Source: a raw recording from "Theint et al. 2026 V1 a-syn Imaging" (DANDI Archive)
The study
Lewy body dementias involve alpha-synuclein aggregates in cortical neurons and impaired visual perception. Thy1-jRGECO1a mice were injected in primary visual cortex (V1) with alpha-synuclein pre-formed fibrils, which seed aggregates, or a control solution, then imaged awake through a cranial window over the following months. The study asks how this pathology affects spontaneous and visually evoked neuronal activity.

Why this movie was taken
It is one of many recordings, here of spontaneous activity in front of a black screen 4 months after injection; the file does not say which injection this mouse received. The mouse is awake and head-fixed; the plane is in upper-layer V1, depth not given. jRGECO1a, a red calcium indicator, brightens in neurons and their processes when they fire; it does not report aggregates. Left: fluorescence. Right: rise above baseline (dF/F against each pixel's 30th percentile, black 0% to white +76%); faint flickering grain is photon noise. The clip is a 59.6 s excerpt, 150 frames 0.4 s apart, each averaging 4 raw frames taken at 10 Hz, so fast events are blurred. Frames were rigidly aligned and smoothed; motion in depth and bleaching are uncorrected. Pixels 1.1 µm.

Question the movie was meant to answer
Without a patterned visual stimulus, which parts of the field change in fluorescence, when, and how strongly?

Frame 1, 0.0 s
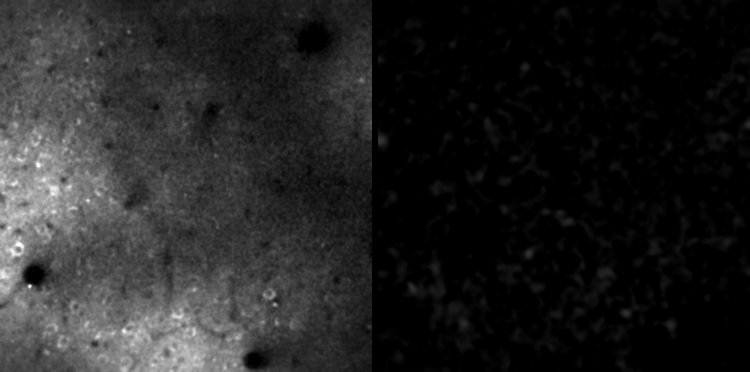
This patch of upper-layer visual cortex is near its quiet baseline: almost no part of the dF/F map rises clearly above the photon grain, and a faint spot at the edge of the field is too weak to call a firing cell.

The Thy1 promoter drives jRGECO1a mainly in excitatory pyramidal neurons. Several somata appear as bright rings, because the indicator fills the cytoplasm and is largely kept out of the nucleus. The diffuse glow between them is neuropil, the unresolved mesh of dendrites and axons. The large dark discs, roughly 27 and 38 µm across for two of them, are probably vessels cut across, which carry no indicator. Somata stand out mostly in the brighter patches, so uneven expression, depth or optical access may hide cells elsewhere.

When a neuron spikes, voltage-gated channels admit calcium, which binds jRGECO1a and brightens it; the signal outlasts the spikes as calcium is cleared. Without patterned input, V1 still receives recurrent, thalamic and arousal-related drive, so cells may fire singly or with the neuropil in shared events. Seeded alpha-synuclein, normally a presynaptic protein, could disturb that balance, but this mouse's injection is unknown and aggregates are invisible here. Baseline is each pixel's own 30th percentile, so darkness means low activity relative to this minute, not proven silence.

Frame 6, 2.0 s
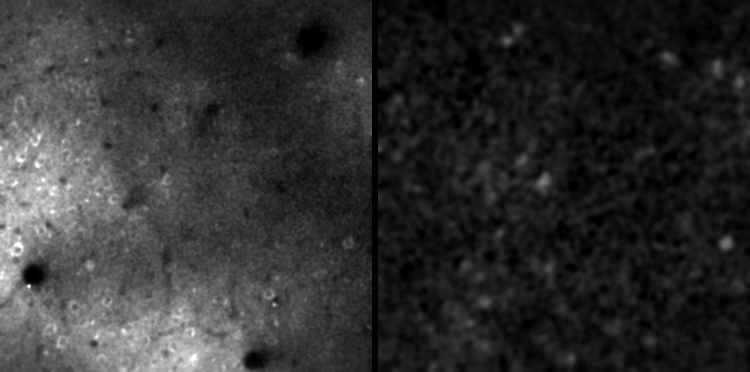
Individual neurons are probably firing brief, sparse calcium transients at different times while the surrounding neuropil changes only weakly. A cell in the upper-left cortex brightens by 0.4 s, stays up at 0.8 s and has faded by 1.2 s. Another, well away from the left-hand vessel on the side of the lower margin, is faint at 0.8 s, peaks near +55% at 1.6 s and is less than half that at 2.0 s. By then one cell near the centre and one near the right edge stand out, both only about +30%. Such staggered activity fits a few spikes per cell driven by local recurrent input. The quick fall fits this indicator: in Thy1-jRGECO1a mice its half-decay in V1 is 0.11–0.18 s under anaesthesia [PMC6181368], shorter than one sample here.

The diffuse signal also lifts modestly: first in the upper left, then across most of the field at 2.0 s. This may be shared weak input to dendrites and axons. However, vessels and inactive somata also change slightly in appearance at 1.6–2.0 s, so a small movement in depth probably contributes and could bring some somata into focus. No synchronous population burst is visible.

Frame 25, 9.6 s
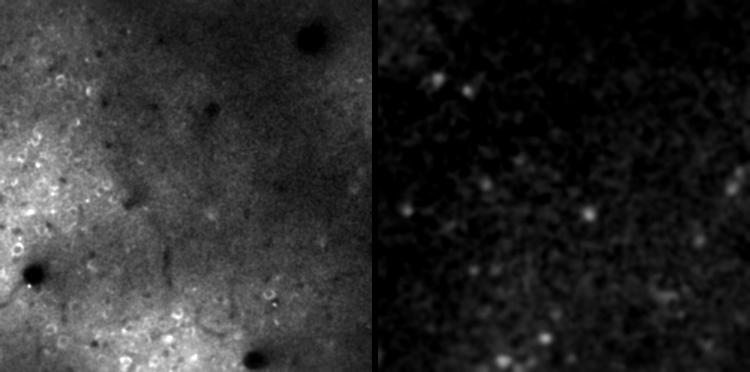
Spontaneous activity keeps passing among small sets of neurons, and some cells are recruited together and more than once. At 3.6 s several upper-left somata are up, and at 4.8 s a tight upper-left group and a centre-left soma (about +65%) brighten at once. At 9.2 s two upper-left neighbours rise together to near the top of the dF/F scale, then fall to less than half by 9.6 s. The inner of this pair was already active at 3.2–3.6 and 4.8 s. One central soma is up from 4.4 to 6.4 s and again at 8.4 s, and another at the lower margin at 4.4–5.6 and 8.4–9.6 s. Renewed spiking probably drives each return, since the spots stay in place on somata. Calcium leaves the 9.2 s pair within one sample, so the central cell's weak signal lasting two seconds is more likely continued firing than slow clearance.

The neuropil is raised at 3.2 s, mainly away from the upper left, low at 7.2 s and raised again at 9.2 s with the upper-left pair. Yet cells are bright at 4.4 and 9.6 s over mostly dark neuropil, so somatic firing is only loosely tied to it. Fluctuating shared input could explain the swings; small depth movements, at about 3.2–4.0 and 9.2 s, remain an alternative.

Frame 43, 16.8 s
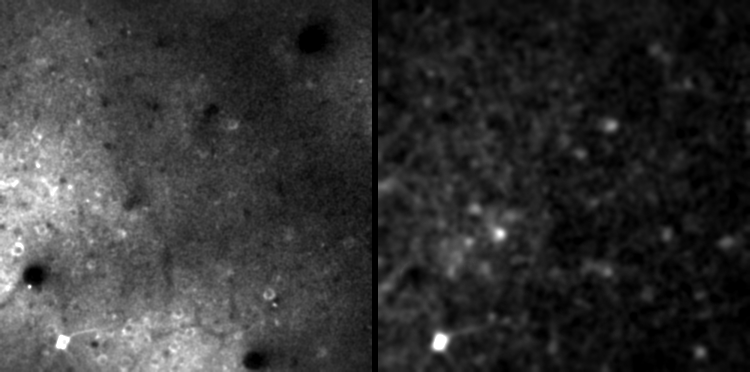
One neuron in the lower left has probably moved from weak firing to a strong spike burst. Its soma is only faintly raised at 13.2 s, clear at 14.4 s and about +50% at 15.6 s. It drops sharply at 16.0 s, then climbs at 16.4 s and reaches the top of the dF/F scale (about +76%) at 16.8 s, so its true peak may be higher. A thin process running from this soma brightens with it at 15.6, 16.4 and 16.8 s and dims with it at 16.0 s, though its change is much smaller. It is probably a dendrite lying in the plane, admitting calcium as spikes back-propagate, though an axon is possible. Movement in depth is a poor explanation, since neighbouring somata do not brighten alike and the vessels look the same throughout.

Other cells keep turning over. A centre-left soma flares repeatedly between 10.8 and 12.4 s and is gone by 13.2 s, while upper-left somata stay active from 12.0 to 13.2 s and are up again at 15.6 s. Neuropil is darkest at 10.0, 14.4 and 16.0 s. It rises from 16.4 s and more at 16.8 s, mostly on the left around several active cells, suggesting local shared input rather than a field-wide burst.

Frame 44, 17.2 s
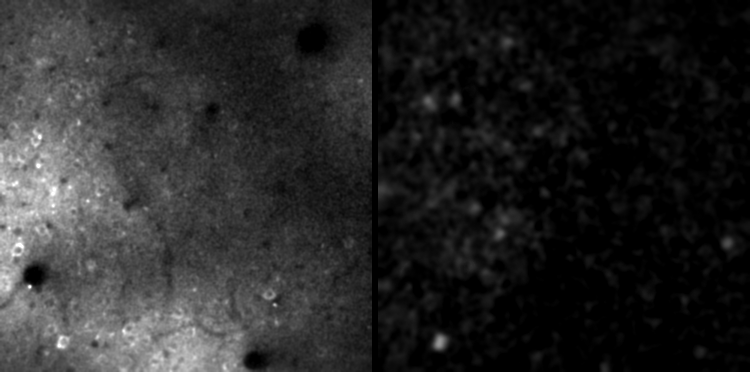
The burst in the lower-left neuron ends and the surrounding network quietens with it, all within 0.4 s. The soma falls from the top of the dF/F scale to about +40%, its process returns to baseline, and the neuropil drops from about 8% to between 2 and 3%, with the right side almost dark. Calcium clearance is fast enough: in Thy1-jRGECO1a mice the half-decay in V1 is 0.11–0.18 s under anaesthesia [PMC6181368], well inside one sample.

A depth shift is a weaker explanation. The lower-margin capillary keeps its contrast, and vessels and inactive somata keep the arrangement of the preceding two seconds; only a thin dark arc in the upper field, probably a capillary, stands out more. The process and the ring-shaped soma above the centre drop out of the fluorescence because that image also carries the calcium signal.

A joint fall of cells and neuropil fits the end of a shared input, local or arousal-related, though nothing here identifies it. The silence is not complete: two upper-left somata stand out slightly more and a cell near the right edge persists, so some neurons are outside whatever drive has ended.

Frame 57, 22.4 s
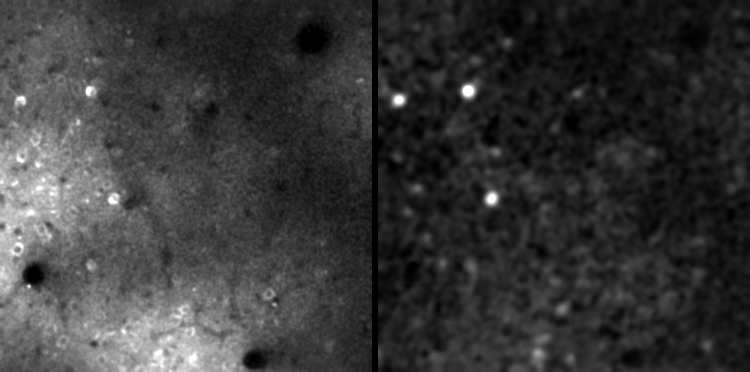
Sparse firing has given way to a stronger, more coordinated event. Three separate somata, two in the upper left and one left of centre, reach the top of the dF/F scale at 22.4 s, so their true peaks may be higher. The centre-left neuron starts at about 21.2 s and is clearly up at 21.6 s over very dark neuropil; the upper-left pair rises within the next 0.8 s as neuropil lifts across the field, to about 10%. Shared recurrent or arousal-related input could drive both, though most visible somata do not join. Vessels and inactive somata change in appearance over 21–22.4 s, most at 22.4 s, so the tissue has probably moved in depth. That may contribute to the neuropil rise and to the pair's appearance, but less easily to the centre-left onset.

Before this, strong transients occur one or two cells at a time, which supports no lasting silence after 17.2 s. A soma left of centre flares at 18.4 s and is down by more than half at 18.8 s. Another near the lower margin rises at 19.2 s and, with a neighbour along that margin, reaches the top of the scale at 20.4 s. The lower-left soma keeps a faint signal until 18.8 s and is near baseline by 20.0 s; a few late spikes probably prolong it.

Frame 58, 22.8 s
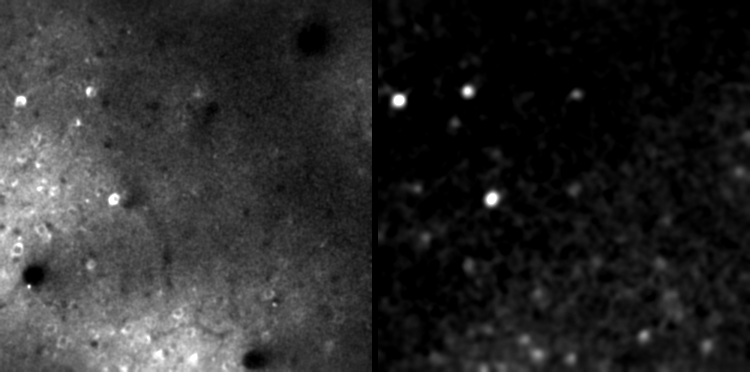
The three strongly active neurons stay loaded with calcium while the surrounding signal collapses, so their firing is probably genuine and not part of a general brightening. The centre-left soma and the outer upper-left soma still reach the top of the dF/F scale, and the inner upper-left soma has dimmed only slightly, as its calcium begins to clear or its firing slows.

Neuropil darkens within 0.4 s across the upper and central cortex but stays faintly raised lower down and to the right. Vessels and inactive somata keep the new arrangement they took up at 22.4 s, and the lower-margin capillary stays visible in both samples, so the tissue has not moved back. The neuropil can therefore fall while the plane holds, which favours a brief shared input at 22.4 s that has now ended, with the three somata firing on without it.

Weaker spots, including an upper-central cell and several near the lower margin, stand out more against the darker surround, and some are probably firing weakly.

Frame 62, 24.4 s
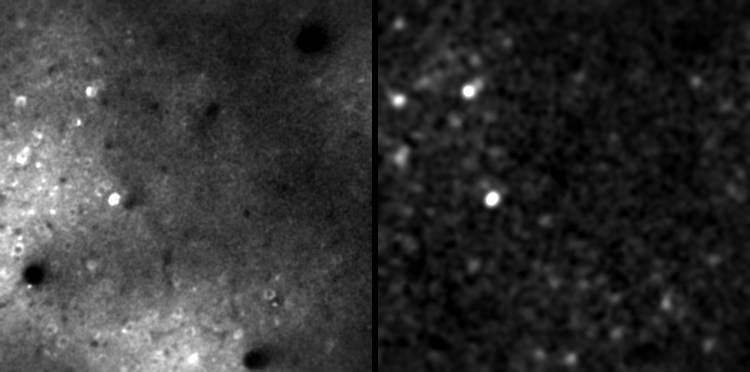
The three strongly active neurons now follow different courses, so they are probably not locked to one shared drive. The centre-left soma stays at or near the top of the dF/F scale throughout, about 2.8 s after it was first clearly up. With an indicator this fast, that means repeated spiking rather than slow clearance from a single burst. The inner upper-left soma dims sharply by 23.2 s, then recovers and is at the top of the scale by 24.0–24.4 s, probably as new spikes readmit calcium. Its outer neighbour instead declines to about +40% by 23.6–24.0 s before rebounding at 24.4 s. Their opposite changes between 23.2 and 24.0 s cannot come from a uniform focus change.

Neuropil is almost dark in the upper cortex at 23.2 s but rises across the field at 24.0 s, more in the upper left, and climbs a little further at 24.4 s. Vessels, including the lower-margin capillary, keep their appearance over these samples, so renewed shared input is the likelier cause, and it may also have helped the outer soma rebound.

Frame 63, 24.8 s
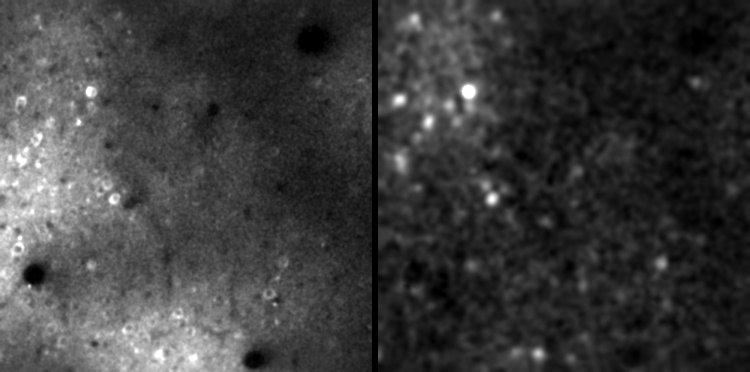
The network enters its broadest activity so far: about 25 somata stand above +30%, and neuropil rises over the whole field, most in the upper left (about 18%). The inner upper-left soma remains at the top of the dF/F scale, its outer neighbour dims only slightly, and a soma between and below them brightens newly to near the top, with others around it. Recurrent excitation within this upper-left group, or a shared arousal-related input that reaches it most strongly, could produce such a rise; the movie cannot separate them.

A new depth shift is unlikely, because vessels and inactive somata look as they did at 24.4 s. Nor is the plane held since 22.4 s enough, because at 23.2–23.6 s the same plane showed dark neuropil and few active cells.

The centre-left soma moves the other way. It falls clearly within 0.4 s, as calcium is cleared once its firing slows. It turns from a nearly filled disc into a ring because its cytoplasm no longer swamps the indicator-poor nucleus. One cell quietening while its neighbours are recruited again argues against a single uniform drive.

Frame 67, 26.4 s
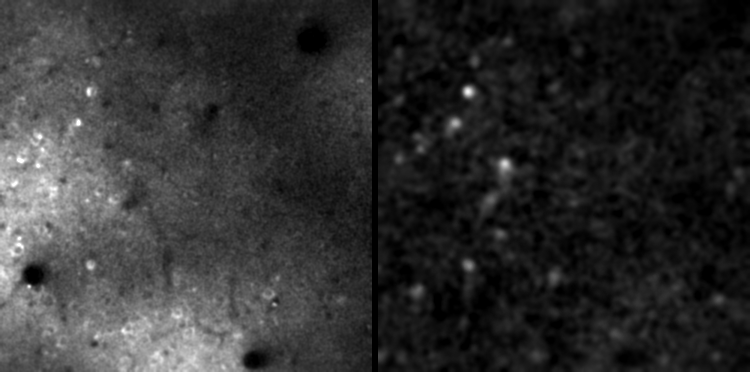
The broad event continues and then fades, and several neurons go through quick rounds of firing within it. At 25.2 s about 26 somata stand above +30%, including one near the upper-left corner that reaches the top of the dF/F scale. The centre-left soma and the outer upper-left soma are low at 25.2–25.6 s, near the top together at 26.0 s and low again at 26.4 s. Calcium can do this, since the half-decay of Thy1-jRGECO1a in V1 is 0.11–0.18 s under anaesthesia [PMC6181368]. The vessel beside the centre-left cell and the inactive somata around both keep their appearance, so near-simultaneous spiking in the two cells, perhaps from common input, is likelier than a jump in depth. A small, brief shift cannot be fully excluded.

The inner upper-left soma stays at the top of the scale until 26.0 s and dims at 26.4 s, so it probably kept firing. Just below it, a close pair of spots brightens by 25.2 s and partly persists.

The neuropil halves over about a second, from about 12% to 6%, always strongest in the upper left at first. At 26.4 s a soma above the centre-left cell strengthens with a faint tail, and an elongated signal lies beneath it; these may be active dendrites in the plane.

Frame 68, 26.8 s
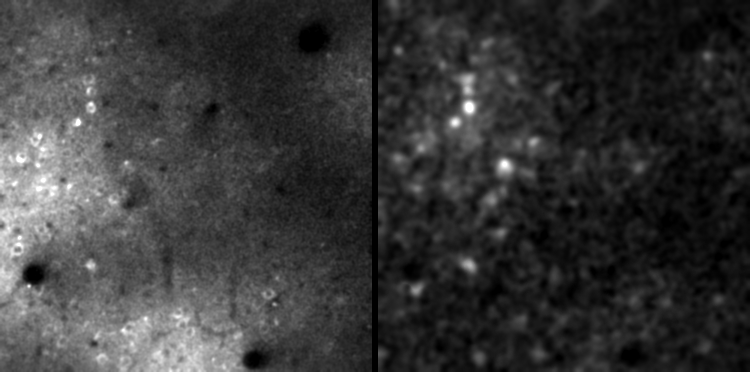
The upper-left network surges again, with new members taking the lead. The inner soma, brightest there at 26.4 s, declines a little further to about +53%, while one directly below it, barely visible before, reaches the top of the dF/F scale and another above it rises to about +50%. More than 20 somata stand above +30%. The vessels and inactive somata hold their positions and sharpness over this step, so spike bursts explain the change better than a new plane. The two cells look newly sharp in the fluorescence because calcium has filled their cytoplasm with signal.

Neuropil roughly doubles in the upper left, from about 7% to 15%, and rises much less elsewhere, so this is a local event. Neighbouring pyramidal cells exciting one another would fit, as would common input to the group; at 0.4 s per sample their order cannot be resolved.

The adjacent upper-left soma brightens, and the one above the centre-left cell strengthens further. The latter's tail and the elongated signal beneath shrink and fragment, perhaps as calcium clears from dendrites faster than from the soma.

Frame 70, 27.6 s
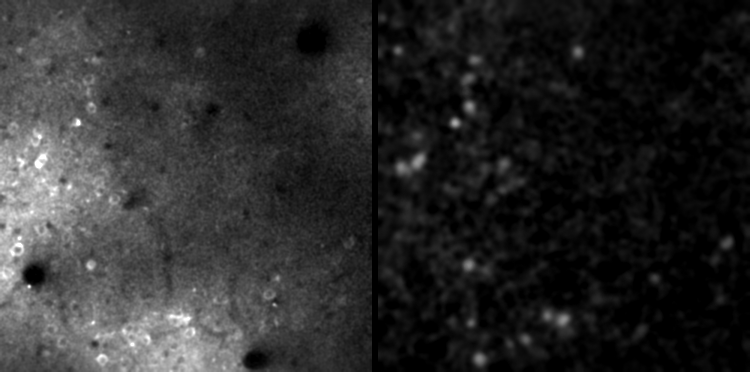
Several separate neurons probably fired almost together at 27.2 s, as the last strong volley of this active spell so far. Within 0.4 s a soma at the top of the upper-left column and one near the left edge reach the top of the dF/F scale, the soma below in that column stays there, and a small group near the lower margin brightens. The vessel lines stay recognisable over that step, so calcium entry fits better than refocusing. Neuropil was already high and stays so, at about 9%, so a continuing shared drive is possible.

At 27.6 s most of these signals dim together and neuropil falls to about 4%. The top soma loses more than half its signal in 0.4 s, which clearance in this fast indicator can explain. The tissue is also drifting gradually in depth, away from the plane it has held since 22.4 s, so some of the loss may be optical. The left-edge soma dims as its immediate neighbour brightens, through firing or this drift. The lower-margin group persists more weakly, supporting real calcium there, and the soma above the centre-left cell fades over both steps.

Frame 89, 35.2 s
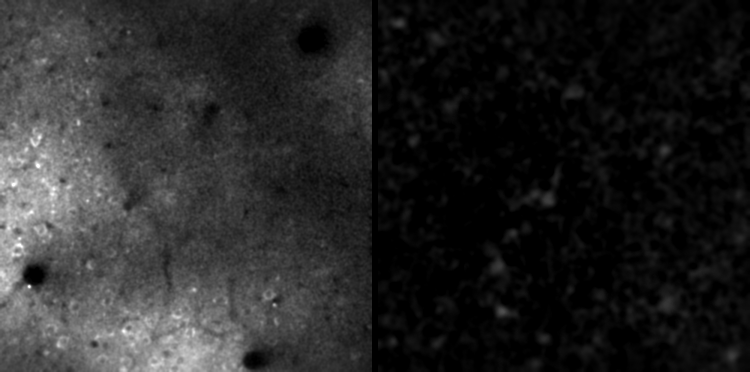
The cortex falls from its active spell into a deep lull, then returns to sparse, rotating activity in which a few neurons carry most of the signal. Different left-sided somata reach or near the top of the dF/F scale one after another: one at 28.0 s, one near the left edge at 28.4 s, and the top of the upper-left column at 28.8 s, over darkening neuropil. At 29.6 s the dF/F map is almost black everywhere and fluorescence is about 10% below its usual level in every quarter. Low spiking is one cause; blood absorbing more light as vessels dilate can also dim two-photon signals [PMC12119086], so the dip need not be all neural.

Activity then rebuilds. The inner upper-left soma is up at 31.2–32.4 s and again at 34.4 s, and a soma away from the left-hand vessel returns weakly at 32.4–32.8 s. The strongest event is at 33.6 s, when a soma below the centre-left cell reaches the top of the scale as neuropil rises to about 6%, mostly in the lower half. An upper soma nearer the centre follows at 34.0–34.4 s. By 35.2 s no soma is strongly active, and a faint branched signal near the centre is probably a dendrite.

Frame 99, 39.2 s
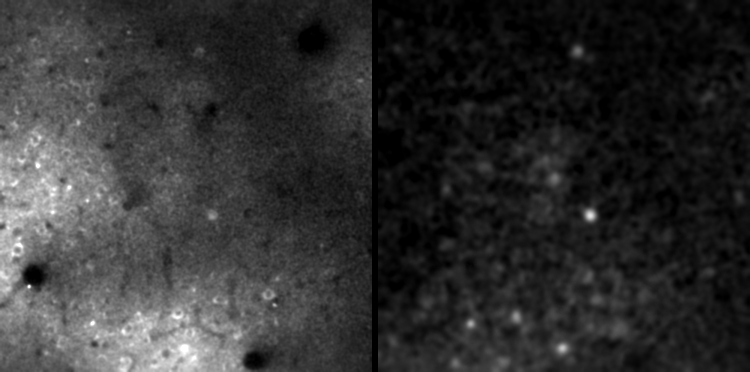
Sparse, mostly low-amplitude activity persists until several separated neurons brighten together at 39.2 s. The inner upper-left soma is up at 35.6 s. At 36.0 s a few upper-left somata rise modestly with the neuropil, a little more on the left; these weaken by 36.8 s, and by 37.2 s the field is almost dark, so any shared drive was weak and short. A soma left of centre, also active earlier, fires alone at 37.6 s.

The branched central signal reappears at the same place, faintly at 37.2 s, more strongly at 38.0 s and weakly at 38.4 s, so it is a real neuronal structure and not grain. It could be a dendrite or a cell cut at its edge, with renewed calcium entry raising its signal.

At 39.2 s a soma right of centre nears the top of the dF/F scale, with weaker cells above it and near the lower margin, while neuropil lifts mainly across the lower cortex. Vessels and inactive somata look the same as at 38.8 s, so this is probably firing, with shared recurrent input a likely link between the cells and the neuropil. The lower-margin cells differ from those at 38.4 s, which shows that membership changes from one event to the next.

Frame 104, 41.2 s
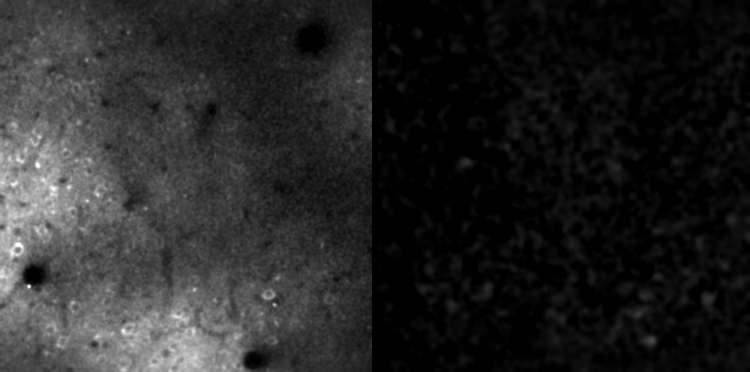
The cortex passes through one more broad but brief rise and then settles to near baseline. The soma right of centre stays in place as it dims from near the top of the dF/F scale at 39.2 s to moderate at 39.6 s and faint at 40.0 s. This stepwise fall fits calcium clearance after a short burst, perhaps with a few late spikes; the lower-margin cells and neuropil drop at the first step too, as shared input would if it ended.

At 40.0 s neuropil lifts to about 7% across the field, slightly above its level at 39.2 s and most on the left, but only faint somata accompany it. Input reaching dendrites and axons without driving many visible cells to fire would look like this. By 40.4 s one centre-left soma is strong; at 40.8 s it has nearly gone while adjacent somata above it carry a modest signal. Bright lower-margin cells change likewise. Vessels and inactive somata hold their appearance, so these quick swaps are probably brief bursts in different cells, each cleared within one sample, and need not mean one excites the next.

Only faint remnants persist at 41.2 s, with the same vessels in view, so the visible cells really are quiet.

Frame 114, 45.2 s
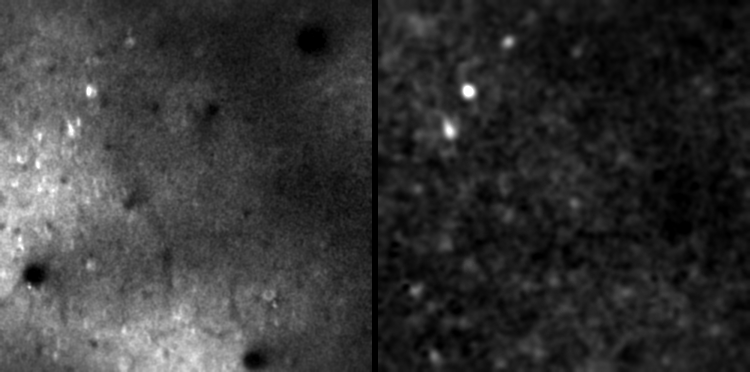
The cortex moves from near-quiet, scattered firing to strong activity in a few upper-left neurons. At 42.4–42.8 s a soma near the lower margin brightens. By 43.2 s its neighbour to the left is much stronger over very dark neuropil, while the first persists weakly. The capillaries stay visible, so calcium entry from a spike burst is the likelier cause. Both cells are near baseline by 44.0 s.

At 43.6 s vessels and inactive somata change in appearance as neuropil rises from about 1% to 5%, so the tissue has probably moved in depth. An upper-left pair is up by 44.0 s. The inner one fades at 44.4 s but nears the top of the dF/F scale at 44.8 s and reaches it at 45.2 s in the same place, so it probably fired again more strongly. A soma just below it also reaches or nears the top and another above it brightens, as neuropil rises to about 9%, most in the upper left. Shared recurrent or arousal-related input could drive this. Somata at 45.2 s look stretched, so the tissue also moved sideways during that sample, which blurs cell outlines. The neuropil had already begun rising at 44.8 s, so the smear alone does not explain it.

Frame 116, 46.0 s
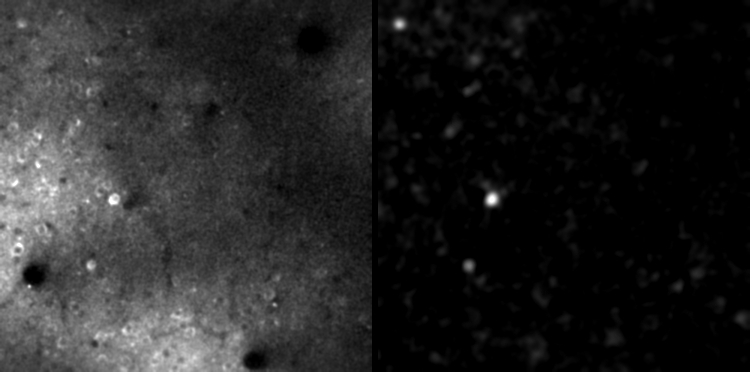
The active set passes from the upper-left neurons to a centre-left one, though this need not be one group exciting another. The two upper-left somata that were brightest at 45.2 s still stand near +60 to +70% at 45.6 s and are only faint at 46.0 s. Calcium clearance is fast enough for this, but the stretched bodies give way to compact ones and the vessels and inactive somata shift modestly by 46.0 s, so movement may add to the fall.

The centre-left soma is absent at 45.2 s, strong at 45.6 s and near the top of the dF/F scale at 46.0 s. Its further slight rise as neuropil collapses to near dark suggests it is firing and not merely refocused. Faint extensions beside it could be proximal dendrites or an adjacent ring.

Neuropil falls from about 8% at 45.6 s to 1% at 46.0 s. The lower-margin capillary stays in view, so an end to shared input is at least as likely as movement. A cell at the upper-left corner and a weaker one in the lower left still stand out, so, as after 22.4 s, a few neurons outlast the network event.

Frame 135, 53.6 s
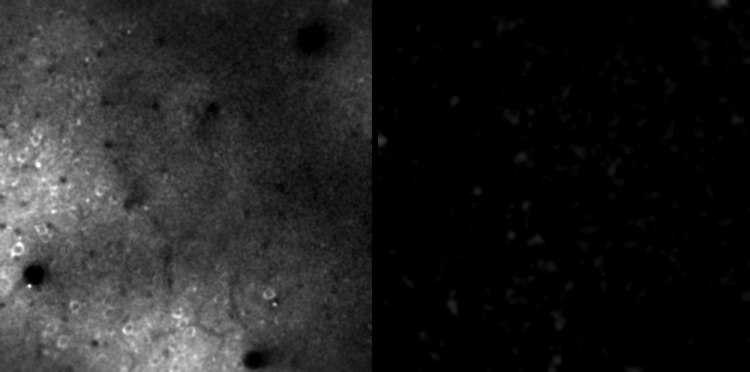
After 46.0 s the whole field sinks into its deepest lull, then a few neurons return to strong activity while most visible somata do not join. At 46.8 s the dF/F map is almost black and fluorescence is 10–15% below its usual level in every quarter. Reduced firing probably contributes, but vessels and inactive somata also change at 46.4 s, so movement in depth may too. The largest vessel looks slightly wider than just before; extra blood absorbing light [PMC12119086] is a further possibility.

The centre-left soma is gone by 47.2 s, and a weak spot there at 49.6 s is its neighbouring ring. At 51.2–51.6 s the original soma is at the top of the dF/F scale and halves by 52.0 s. Its return in place strengthens the case for firing at 46.0 s, although the plane moved slightly at 51.2 s.

An upper-left soma also up at 51.2 s weakens and is bright again at 52.4 s, when its outer neighbour saturates; a cell right of centre has been up since 51.6 s.

Neuropil shifts separately: raised toward the lower right at 48.4 s and in the upper left at 48.8–51.2 s, then weakly across the field. By 53.6 s nearly everything is at baseline, with vessels unchanged, so firing has probably stopped and calcium cleared.

